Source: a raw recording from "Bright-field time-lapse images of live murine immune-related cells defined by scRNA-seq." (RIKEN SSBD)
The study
Single live mouse cells were filmed without labels, then isolated by an automated cell picker and profiled by single-cell RNA sequencing, which gave each cell its type. One set covers three cell lines (T cell, leukemia, hematopoietic progenitor); another covers primary blood CD4+ T, CD8+ T and B cells.

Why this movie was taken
It is one of many recordings pairing a cell's bright-field appearance with its sequencing-defined type; it was not chosen for a particular event. This cell was assigned to the hematopoietic progenitor line. The lines were apparently imaged as a mixture (inferred from the file name). Greyscale transmitted light, Nikon Ti2-E inverted microscope, 20x objective, one focal plane; brightness is optical contrast and depends on focus, not a reporter. 30 frames, 1 min apart, 0 to 29 min. The 32 x 32 µm crop was enlarged 4x to 400 x 400 pixels (0.08 µm per pixel), so fine detail is limited; contrast is fixed and no frames were dropped or averaged. The crop appears re-centred on the cell, so travel cannot be measured. No treatment, stimulus or control is recorded; medium, temperature and substrate are unknown.

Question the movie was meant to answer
What do this cell's outline, size and internal bright-field texture look like over 29 min, and do they change?

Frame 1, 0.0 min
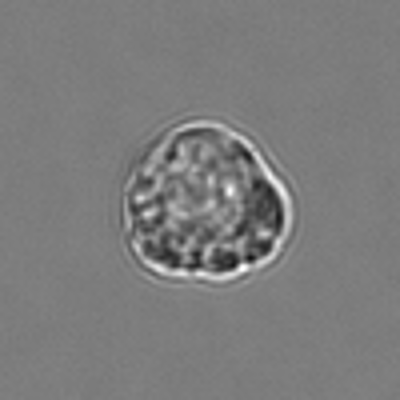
This is a single living mouse cell that sequencing assigned to a hematopoietic progenitor line, cells that keep proliferating while uncommitted. Progenitors of this kind typically have a large nucleus in a modest rim of cytoplasm packed with ribosomes, mitochondria and vesicles. Beneath the membrane, an actin-myosin cortex sets the outline: tension rounds the cell up, while local actin assembly or cortical weakening pushes out lobes. With no stimulus recorded, the movie probes this baseline activity, asking whether shape, size and internal texture hold steady or keep remodelling over half an hour.

At the start the cell appears intact, with a continuous, sharp edge and a crowded interior. It spans roughly 13 µm and is a rounded triangle with shallow bulges instead of a sphere, so its cortex is probably not under uniform tension; a single frame cannot tell a static shape from an active one. A paler, finely mottled central to upper region is probably the nucleus, with coarser, darker cytoplasm crowded around its lower and lateral sides. Small bright bodies may be vesicles, lipid droplets or, over the nucleus, nucleoli; without labels, refractive contrast cannot decide. Neither a cleavage furrow nor detached blebs are visible, so nothing here suggests cytokinesis or cell breakup.

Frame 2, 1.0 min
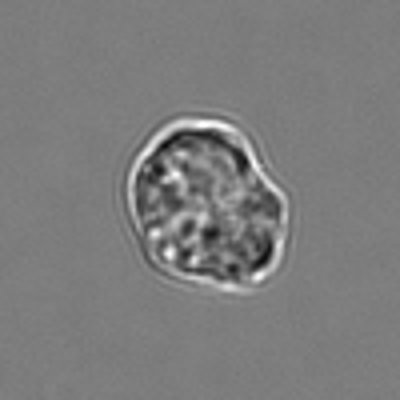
The progenitor reshapes within a minute, so the uneven outline at the start was a passing state and not a fixed form. A shallow concavity now separates a broad, rounded upper lobe from a smaller one at the lower right, while the former left-hand bulge has smoothed. Overall size stays similar, which suggests the cell redistributes its contents instead of swelling or shrinking. The actomyosin cortex is probably contracting or stiffening at the concavity while cytoplasm moves into softer neighbouring regions, although a loosely attached cell rolling over would also present a new profile.

The interior changes just as quickly: the bright body right of centre is gone, and several compact bright bodies now lie near the lower left edge. Cytoplasmic flow, rolling or bodies shifting through the focal plane could each do this, and one-minute sampling cannot link individual bodies. The presumed nucleus is less clearly bounded, perhaps displaced toward the upper right, so its earlier placement remains provisional. The edge is still continuous.

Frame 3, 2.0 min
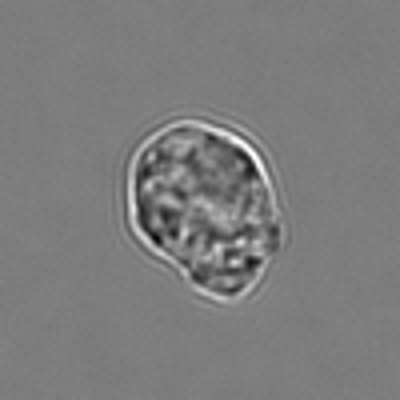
The progenitor keeps remodelling its cortex while staying elongated, about 14 by 11 µm. The concavity on its upper right flank has relaxed into a smooth convex edge, so that indentation lasted under two minutes. A new shallow one has formed at the lower left, setting off a narrower lobe at the bottom, and how long it will last is unknown. Such a shift is more like moving cortical contraction than a stable constriction or a division furrow. With overall size roughly unchanged, cytoplasm is probably being squeezed toward the lobe.

Compact bright bodies now sit in and just above this lobe, and those at the lower left are gone. If they are the same bodies, they moved opposite to the lobe's apparent shift, so simple in-plane rotation fits poorly; out-of-plane rolling remains possible. The smoother upper right interior probably holds the nucleus, leaving granular cytoplasm in the lobe. This resembles the polarity of motile leukocytes, but migration cannot be tested here. On the lower right, the rim fades over a small bulge, perhaps a thin protrusion or an edge out of focus.

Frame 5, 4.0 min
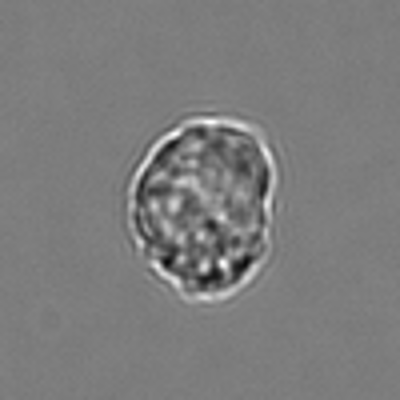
The progenitor keeps a tapered, elongated form while individual bulges come and go. Its length stays about 14 µm against a width near 11 µm, and its narrow end, at the lower right earlier, has swung round to the base by 4 min. A polar cell slowly turning, or a contractile narrow zone creeping around the cortex, would each do this. The faint bulge on its lower right is gone by 3 min, replaced by a continuous rim, so it was probably a short-lived protrusion or bleb. At 3 min a pale, thin margin instead lies outside an inner arc on the upper left, and by 4 min that flank is smooth again. This would fit membrane briefly lifting off the cortex before actomyosin reassembles and pulls it in, although a thin lamella or a fold seen edge-on could look the same.

The lower left indentation persisted through 3 min and is only shallower now. A new concavity has deepened on the right flank, and the bottom lobe has broadened into an ovoid cell of similar size. Coarse, bright-bodied cytoplasm again fills the narrow lower end beneath a smoother upper right interior, modestly supporting the proposed nuclear position, though this contrast was weaker at 3 min.

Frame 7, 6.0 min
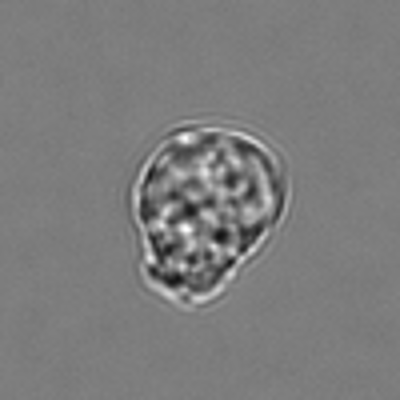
The progenitor sharpens the taper it has carried since the second minute: by 5 min it has drawn in below its middle on both sides, leaving a broad, rounded upper body and a tapered, blunt lower end. At 6 min the taper persists, about 7.5 µm wide near the narrow end against 11 µm across the body, with a concave left flank and a small knob at its base. The narrow end has also swung further, from the base toward the lower left, so the axis keeps turning the same way. Overall size stays similar, so contents are probably being redistributed, with stronger actomyosin contraction around the narrow end squeezing cytoplasm toward the broad one.

The broad end is where the membrane looks active. A pale margin outside an inner arc reappears on the upper left at 5 min, then a similar one lies on the upper right at 6 min. Successive blebs or thin lamellae would fit a leukocyte-like front opposite a contractile rear, though migration remains untested and rolling could shift the profile.

Coarse mottling now reaches the upper right, weakening the nuclear placement there.

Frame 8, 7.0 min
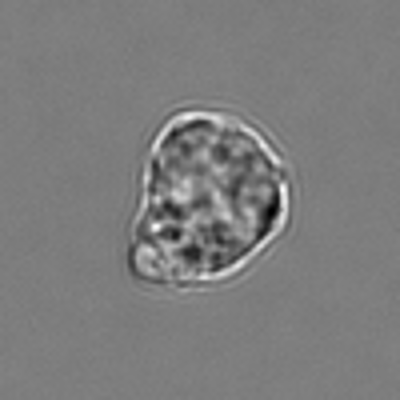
The progenitor pushes out a rounded lobe, roughly 2-3 µm across, at its narrow lower left end, where the small knob sat a minute ago. The lobe's interior is paler and less granular than the neighbouring cytoplasm, and a dark arc partly separates the two. This fits a bleb: pressure drives fluid cytoplasm through a weakened patch of cortex while larger organelles lag behind. In other cells blebs expand in 10-30 s and retract over 1-2 min (PMC4632591), so one-minute sampling would catch each only once or twice. A uropod-like rear knob or a fold brought into view by rolling is also possible. The lobe's rim is dark where most of the cell's edge is bright, so it probably lies at a different height.

Meanwhile the pale upper right margin is gone and that flank has flattened, as expected if a bleb or lamella there was retracted. The cell as a whole keeps its long axis and its taper, and the left flank remains concave. My reading of an active broad front opposite a contractile rear is weakened, because protrusion now appears at the narrow end, although contraction there could itself raise the pressure for a rear bleb. The nucleus still cannot be placed confidently.

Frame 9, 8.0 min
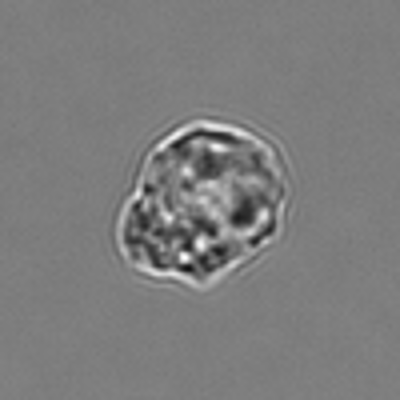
The progenitor replaces its small, clear lobe with a much broader bulge, about 7 µm across, along the lower left flank, so its taper almost disappears while its long axis remains. That axis, still about 14 by 11 µm, has turned a little further in the same direction as before, with the coarse, bulging end toward the lower left. Dark granular cytoplasm fills the bulge up to a continuous bright rim, with a notch on the left flank and a shallow dip at the base marking its limits. One possibility is that the bleb widened and organelles followed the fluid in as the cortex re-formed. Alternatively, the bleb retracted and a neighbouring region swelled, or the cell rolled; one-minute sampling cannot separate these.

Elsewhere the outline turns angular, with a blunt corner at the top, a sharper point at the base and a slight dent low on the right flank. Such corners suggest uneven cortical tension, or perhaps a point of attachment at the base. Overall size is similar, so contents are again redistributed. Compact bright bodies and coarse granules crowd the lower left, opposite a paler central to upper right region, which modestly revives the nuclear placement there. The dark patch with a bright crescent at lower right remains unidentified.

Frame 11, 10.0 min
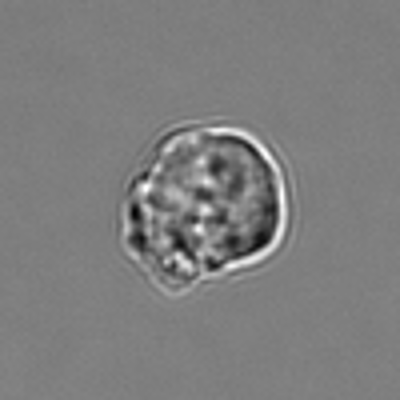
The progenitor smooths its broad lower left bulge and then protrudes there again, without giving up its long axis. At 9 min the left notch and basal point have smoothed, probably as cortical tension evened out, while a thin-margined bulge appears on the lower right; the cell still measures about 13.5 by 11 µm, elongated toward the lower left. By 10 min the right side is one smooth, taut-looking arc, and activity has moved to the left: the upper left margin is pale, the left flank is scalloped, and a faint-rimmed lobe about 4 µm wide protrudes at the lower left. Bright bodies lie inside this lobe, so unlike the clear lobe at 7 min, it already contains granular cytoplasm. Protrusion thus returns to the same, organelle-rich end of the cell.

A dent shifts from the right flank to the lower right and then the base, and the dark patch also moves from lower right to base by 9 min. This is the same sense in which the long axis has been turning, so the whole cell may be rotating, though rolling or contraction travelling around the cortex could look alike. Simple rotation is insufficient, because the bulge changes sides of the dent. Size remains similar, and no furrow spans the cell.

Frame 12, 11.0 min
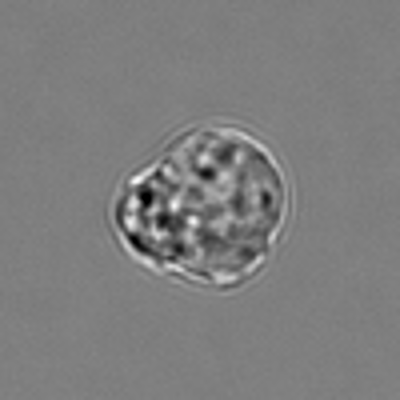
The progenitor takes in its lower left lobe and restores a clear taper, with a blunt, narrower end on the left and a broad body on the right. The narrow end has moved round from the lower right at 1 min, through the base, to the left, turning roughly 90° at about 9° per minute. This looks like one persistent polarity slowly turning, not a new polarity at each step. The scalloped left flank has merged into one rounded contour below a flattened, slightly concave upper left side, which suggests that the cortex re-formed around the lobe and pulled it into the cell body. Overall size is similar, so the lobe's contents were probably kept and not shed.

Coarse dark and bright bodies, probably organelles or vesicles, crowd the narrow end, while the broad right and lower right interior is mostly finer-textured. A nucleus in the broad part with organelles gathered behind it would resemble a motile leukocyte with a uropod, but travel cannot be measured and the nuclear boundary is unresolved.

The smooth right arc is now interrupted by a small notch at the lower right, beside a rounded bulge at the base. This does not continue the dent's earlier path, so separate local contractions are probably superimposed on the slow turn.

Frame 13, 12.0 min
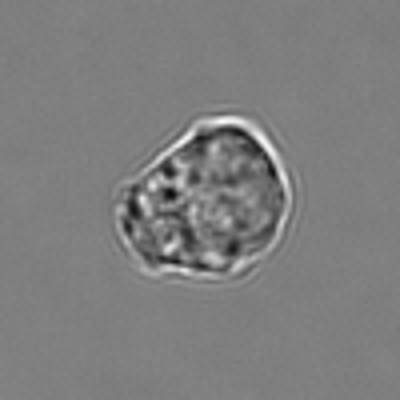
The progenitor keeps the polarity it had a minute ago and sharpens it: a broad, rounded body on the upper right still opposes a blunt, narrower left end. The upper left flank has pulled from slightly concave to nearly straight, the base has flattened between two corners, and the lower right notch has smoothed. Straight edges between corners suggest cortex under tension, perhaps held at points of attachment, although rolling could also present such a profile. Overall size remains similar.

Organelles now look more clearly sorted along this axis. Coarse dark and bright bodies stay in the left half, while the bright and dark pair in the upper body has gone, leaving a finely mottled, roughly rounded region about 7 µm across on the right. This strengthens the case for a nucleus there, though no complete envelope is visible.

The rim over the broad end is thicker and brighter, which may reflect a steeper or refocused edge and not a new protrusion. At the left tip, a faint margin outside the dark bodies could be a small bleb or thin lamella.

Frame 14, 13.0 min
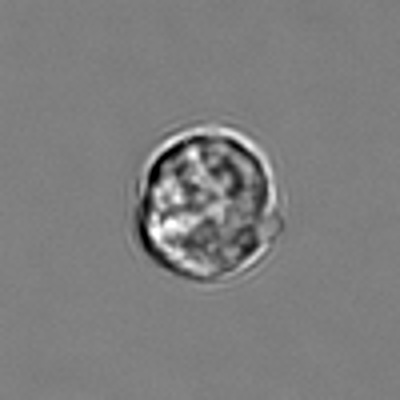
The progenitor abruptly loses its polarity and rounds up, probably because cortical tension rose and evened out, or because attachments at the former corners let go. Its narrow left end, straight flank and flattened base have given way to a compact, nearly circular outline, about 11 by 12 µm compared with roughly 14 by 13 µm. This is the first clear drop in projected area, perhaps a fifth. The cell has probably become taller instead of losing volume, though rolling to an end-on view would also shrink the profile.

On the lower right, a clear bulge about 2 µm across interrupts the bright rim. Its pale, granule-free interior and thin dark edge fit a bleb, as expected if raised pressure found a weak patch of cortex.

Coarse contrast now fills most of the cell, so the left-right sorting and the presumed nucleus on the right are no longer discernible. A thick dark left edge suggests tilt or altered focus, which could exaggerate this interior change. Rounding alone does not show entry into mitosis.

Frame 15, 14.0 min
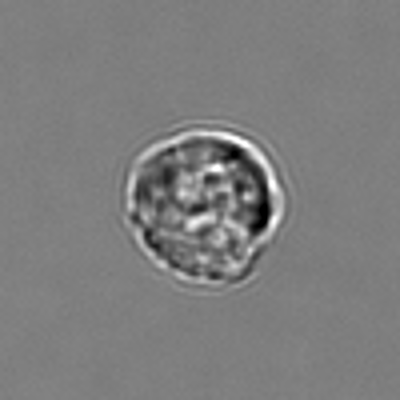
The progenitor spreads a little from its most compact state but stays nearly circular, so the polarity lost a minute ago does not return. It widens to about 12 µm from 11 µm while its height in the image barely changes. Projected area recovers roughly half of the earlier loss, as expected if the cell flattened after a peak in cortical tension, although rolling could do the same. This quick partial recovery suggests a passing contraction more than mitotic rounding, but one more round frame cannot exclude the latter: in mouse lymphocytic leukaemia cells, mitosis before anaphase takes about 30 min (PMC6534395).

The clear bleb on the lower right has gone, leaving a continuous rim with only a shallow swelling just above its site. It was probably retracted as actomyosin re-formed beneath the membrane. Just below, a new notch sets off a blunt lobe at the base, so contraction is again local.

The thick dark edge has switched from left to right, supporting a change in tilt or rolling and making interior comparison unreliable. A faint line crosses the lower left interior, perhaps a fold; with no deep indentation at both ends, it is not evidence of a division furrow.

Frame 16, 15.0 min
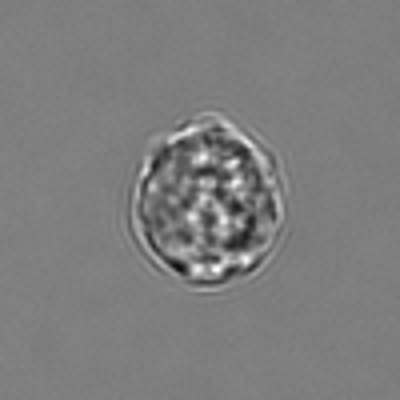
The progenitor lengthens again and draws its top into a blunt peak, now about 13.5 µm from peak to base and slightly narrower than a minute ago. Projected area is similar, so this is probably redistribution, with cortical tension pulling the flanks straight while the top yields outward.

The membrane looks active around this peak. A thin, clear margin lies outside a bright inner arc on the upper left, and another runs along the upper right flank, with a faint smudge beyond the upper left shoulder. Shallow blebs or thin lamellae over an older cortical edge would fit, though an overlapping or tilted edge could look the same.

At the opposite end, the notch and blunt lobe have merged into a smooth base, so that contraction was brief. Three compact bright bodies, probably vesicles or lipid droplets, now sit just inside it. The faint interior line has gone, further evidence against a division plane. Coarse mottling fills the cell, leaving the nucleus unplaced.

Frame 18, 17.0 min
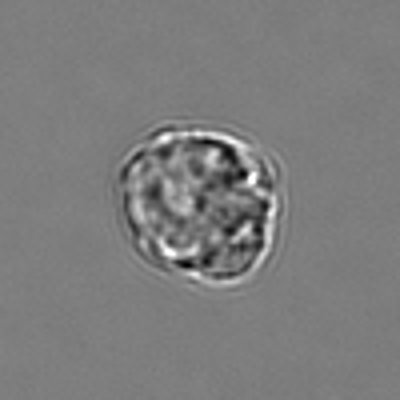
The progenitor draws in its blunt peak and sorts its contents again, with coarse bodies on the right and finer-textured material on the left. By 16 min the top is rounded, as expected if cortical tension evened out there, while strongly contrasting bodies, probably clustered organelles or vesicles, crowd the right side. A pale inner arc now follows the left and lower left edge, and by 17 min a bright crescent lies low on that side. These could be parts of the nuclear boundary, placing the nucleus left of centre, but a membrane fold would look similar. Since the nucleus seemed to lie on the right at 12 min, the cell may have rolled or rearranged internally.

Cortical activity has moved to the base. A small lobe with bright bodies appears there at 16 min, and a broader, finely textured lobe occupies the lower right by 17 min, probably its continuation. Projected area stays similar, so this is again redistribution. The notch beside the lobe is shallow and one-sided, unlike a division furrow.

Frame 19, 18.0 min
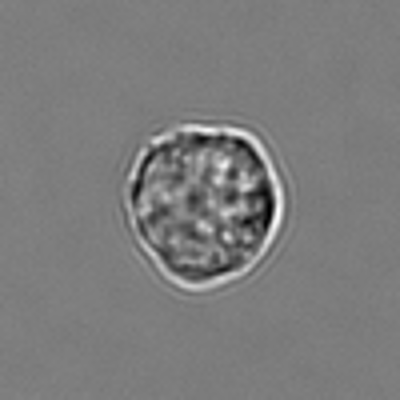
The progenitor smooths its cortex, taking in the lower right lobe and replacing its doubled, broken edges with one nearly continuous rim. This fits actomyosin re-forming beneath the membrane and evening out tension. The small pocket outside the bright body on the upper right has also merged into a smooth flank, as expected for a retracted bleb or unfolded membrane. Projected area does not fall, so the cell did not repeat the compaction at 13 min. Tension is still not uniform: a blunt bulge about 5 µm wide remains at the base beside a shallow lower left dent.

The bright crescent and pale inner arc have disappeared together with the uneven edges. They could have been membrane folds, but the whole interior pattern changes from minute to minute in this cell, so their loss does not decide the matter, and a nucleus left of centre remains unconfirmed. Small granules, probably vesicles and organelles, now speckle most of the interior, somewhat coarser on the right as in the last few minutes. Redispersal could explain this, but the sharper rim suggests that focus or tilt also changed.

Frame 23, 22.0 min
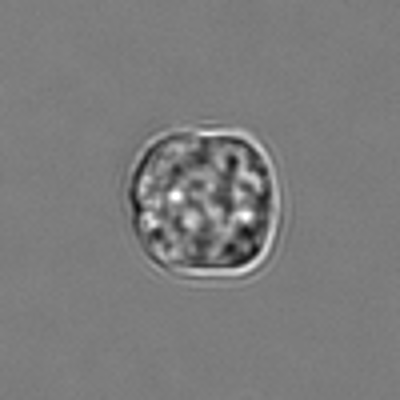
The progenitor contracts mildly, bulges and recovers, then takes a compact, squarish form. By 19 min it has taken in its basal bulge, and projected area has dropped by roughly a tenth, as a general rise in cortical tension would do, while a small pocket forms at the upper right. At 20 min two protrusions coexist: a clear-margined swelling outside a bright inner line at the upper right, resembling membrane lifted off older cortex, and a granular lobe about 5 µm wide at the lower right base. Bulging while the cell is contracted fits pressure escaping where the cortex is weak. Both are gone at 21 min, leaving a nearly round cell of slightly larger area, as expected if actomyosin re-formed beneath them, although rolling could hide either.

Protrusions on nearly opposite sides fit pressure escaping through separate weak cortical patches better than one leukocyte-like front. At 22 min the base and right flank flatten, and a small notch marks the left. The cell now spans about 12 µm each way, with area back near its 19-20 min level. Bright bodies, likely vesicles or lipid droplets, are scattered throughout, so the nucleus remains unplaced.

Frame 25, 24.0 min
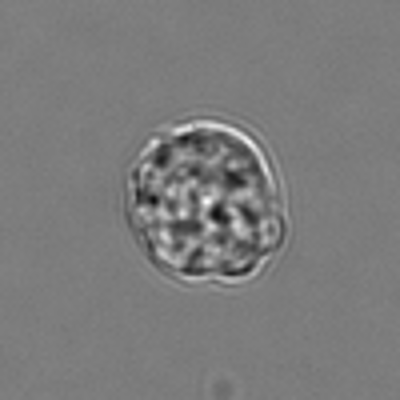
The progenitor leaves its squarish form within a minute and starts another round of bulging. At 23 min its top rises into a blunt, two-cornered cap, while pale, thin margins appear on both flanks. Those margins fit membrane lifting off weakened cortex on opposite sides, again unlike a single leading front.

By 24 min the cap has smoothed into a taut-looking arc. The broad right margin has given way to a small, dark-rimmed lobe, roughly 2 by 3 µm, at the lower right. Cortex may have re-formed over most of the bulge, leaving this remnant, but a new bleb is equally possible. The left edge remains doubled and uneven.

Projected area has risen by only about 5% since 22 min, little more than the doubled edges leave uncertain, so the bulging mostly redistributes contents. Slight flattening or rolling could contribute. A shallow notch at the base has no matching indentation opposite, so it is not a division furrow. Finer texture in the upper interior at 23 min turns coarse again, leaving the nucleus unplaced.

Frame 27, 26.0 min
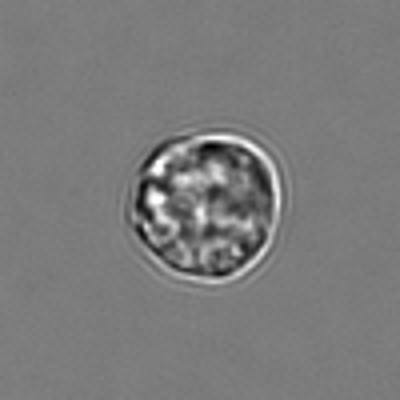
The progenitor ends this round of bulging by pulling in its lobes and rounding up. By 25 min the small lower right lobe and the basal notch have gone, leaving a straight lower right flank and a tapered base, and projected area is already down by about 7%. The upper left margin is scalloped and faint-rimmed there, which would fit shallow blebs or ruffles over weak cortex. By 26 min it too has smoothed, and a nearly circular cell about 11.5 µm across remains with no further loss of area. Lobes were thus withdrawn first and the outline rounded afterwards, as expected if cortical tension rose and then evened out, although rolling could contribute. This is much milder than at 13 min, when a fifth of the area went in a minute, and no clear bleb accompanies the rounding; only a small notch interrupts the left flank.

Bright patches and a thick dark edge on the left, with ring-like contrast near the base, could be clustered vesicles. The altered edge suggests changed focus or tilt, so internal sorting is uncertain and the nucleus remains unplaced.

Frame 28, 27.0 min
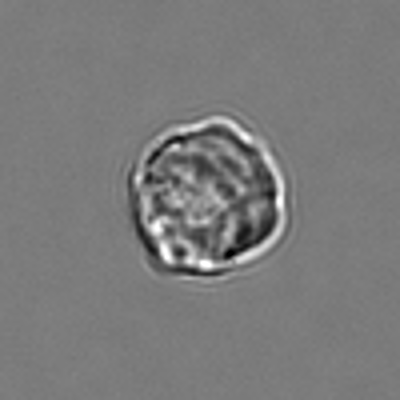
The progenitor loses its circular outline within a minute, but stays compact. It now measures roughly 12.3 by 12.7 µm, with projected area up by 5-10%, as expected if cortical tension fell slightly and the cell flattened, although rolling could contribute. It has not regained the elongated, tapered form it held before 13 min: its length and width have stayed much closer since then. The changing lobes fit short contractions better than the smooth sphere of mitotic rounding, but without a DNA label that phase cannot be excluded.

Relaxation is uneven: the top rises into a blunt peak beside a shallow upper left dip, and the right flank becomes gently angular. Cytoplasm probably pushes out where the cortex yields most. At the lower left and base, a dark outer edge lies beyond a bright inner line, which would fit a shallow bleb or thin lamella, though tilt could double the edge.

Strong bright bodies, likely vesicles or lipid droplets, now cluster along that lower left margin, while finer mottling fills the centre. Curved bands in the upper right could border a central nucleus, but single-frame bands in this cell have been unreliable markers.

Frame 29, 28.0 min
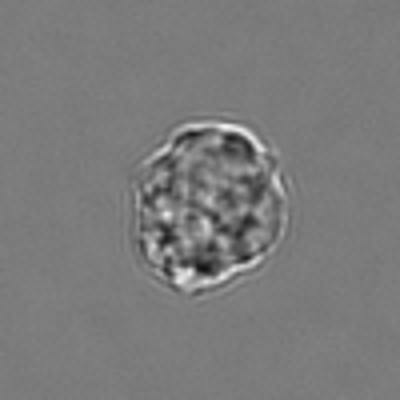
The progenitor resumes bulging after its last rounding, now giving way at several sites at once. Its blunt peak has broadened into a cap about 7 µm wide, bounded by a shallow bend on the upper left and a broken rim with a small pocket on the upper right. Below that break, the right flank swells behind a thin, faint edge, with a paler strip beneath it. This fits membrane pushed out over weakened cortex, while tauter cortex holds the cap's shoulders, although tilt could also thin the rim.

The base has drawn into a blunt point holding one bright patch, probably clustered vesicles or a fold. The cell lengthens by about 1 µm with little change in width, and its projected area shows no clear change beyond what the broken edge leaves uncertain, so redistribution or rolling explains this better than further flattening.

The doubled lower left edge is gone, perhaps because cytoplasm filled a shallow bleb there. The curved upper right bands have vanished too, so they give no lasting support for a central nucleus; coarse mottling fills most of the interior.

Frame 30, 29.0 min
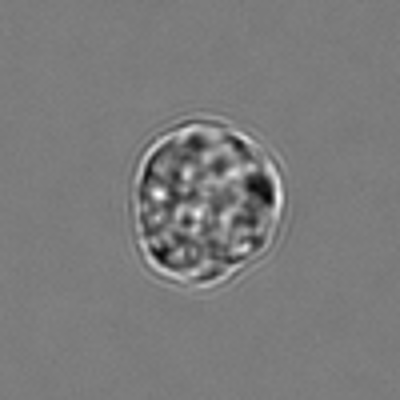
The progenitor ends the film by reabsorbing its bulges into a smooth, egg-shaped outline. The cap's shoulders, the broken upper right rim, the thin-edged right swelling and the pointed base have merged into one nearly continuous rim, as expected if actomyosin re-formed beneath the membrane and evened out tension. Projected area falls by only about 3%, within measurement uncertainty, so this is smoothing of the outline and not another compaction. Rolling could contribute. A shallow lower right dent remains beside the base, where a bright inner line inside the rim could mark a healing bleb or a fold.

The bright basal patch is gone, while compact bright bodies, probably vesicles or lipid droplets, are scattered throughout and a dark patch appears at the right edge. Changed focus may sharpen this texture, and the nucleus remains unplaced.

Over 29 min the cell therefore kept its integrity while repeatedly remodelling its outline, without visible division or breakup. It ends rounder than during its first 12 min and with roughly 8% less projected area. Whether this is typical of the line cannot be judged from this cell alone.

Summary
A progenitor's outline reflects a balance: actomyosin tension rounds the cell, while internal pressure or actin assembly pushes out weak patches of cortex. These molecules were not imaged, so this mechanism is inferred. The cell's behaviour fell into two phases. After starting as a rounded triangle (0 min), it was elongated from 1 to 12 min, about 14 by 11 µm and usually tapered, and its narrow end swung steadily from lower right through the base to the left, about 90° in all. Lobes changed on top of this: a clear, bleb-like lobe at the narrow end at 7 min gave way to a broad granular bulge by 8 min and a granular lobe at 10 min. At 11-12 min coarse bodies filled the narrow end. At 13 min the cell abruptly compacted to about 11 by 12 µm, bearing a small clear bleb. Area partly recovered by 14 min, but the elongated polarity did not return. From then on a rounder cell bulged at changing sites, including nearly opposite sides at 20 min, with milder contractions at 19-20 and 25-26 min, and ended egg-shaped at 29 min. Its edge recovered after each protrusion, without visible division or breakup. Rolling could account for some profile and texture changes.

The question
The movie answers this partly. It answers clearly for outline: the progenitor changes shape every minute, and its mean length-to-width ratio falls from about 1.25 (1-12 min) to 1.08 (13-29 min). Size is answered moderately well: the cell stays about 11-14 µm across, but its projected area averages 8-9% less after 13 min than before. Edge brightness and sharpness are similar in both phases, so focus is not an obvious cause; a taller, rounder cell is likelier than lost volume, which is unknown. Internal texture stays coarse and mottled with bright bodies, but its fine pattern in one minute is unrelated to the next, so organelles cannot be tracked or the nucleus placed reliably. Among three other recordings of the same line, two cells also changed lobes repeatedly and one stayed almost round, so this activity is not unique to this cell but varies.

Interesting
1. Slowly turning polarity. A narrow, mostly coarse-textured end persisted for about 11 min while turning roughly 9° per minute. Confidence is high for the turn and moderate for a front-rear axis; a turning motile cell with a uropod and a passively rotating cell would look alike. Nuclear, centrosome and myosin labels, with uncropped tracking with and without a chemokine gradient, would test whether the axis predicts migration.

2. Loss of polarity at 13 min. Projected area fell by 15-20% within one minute and the cell stayed rounder to the end. A burst of cortical tension, detachment or early mitotic rounding could start this; lobes and continued bulging speak against a smooth mitotic sphere, but 17 min is too short to exclude mitosis. Confidence is high for the change and low for the cause. A DNA and a myosin reporter in three dimensions, with and without ROCK inhibition, would separate these.

3. Clear and granular lobes. Clear lobes at 7 and 13 min contrast with granular ones at 8 and 10 min. Organelles may enter blebs after fluid, or the lobes may form differently. In other cells blebs expand in 10-30 s and retract over 1-2 min (PMC4632591), too fast for this sampling. Confidence is moderate for blebbing, low for the sequence. Membrane, F-actin and mitochondrial labels imaged every few seconds would test this.

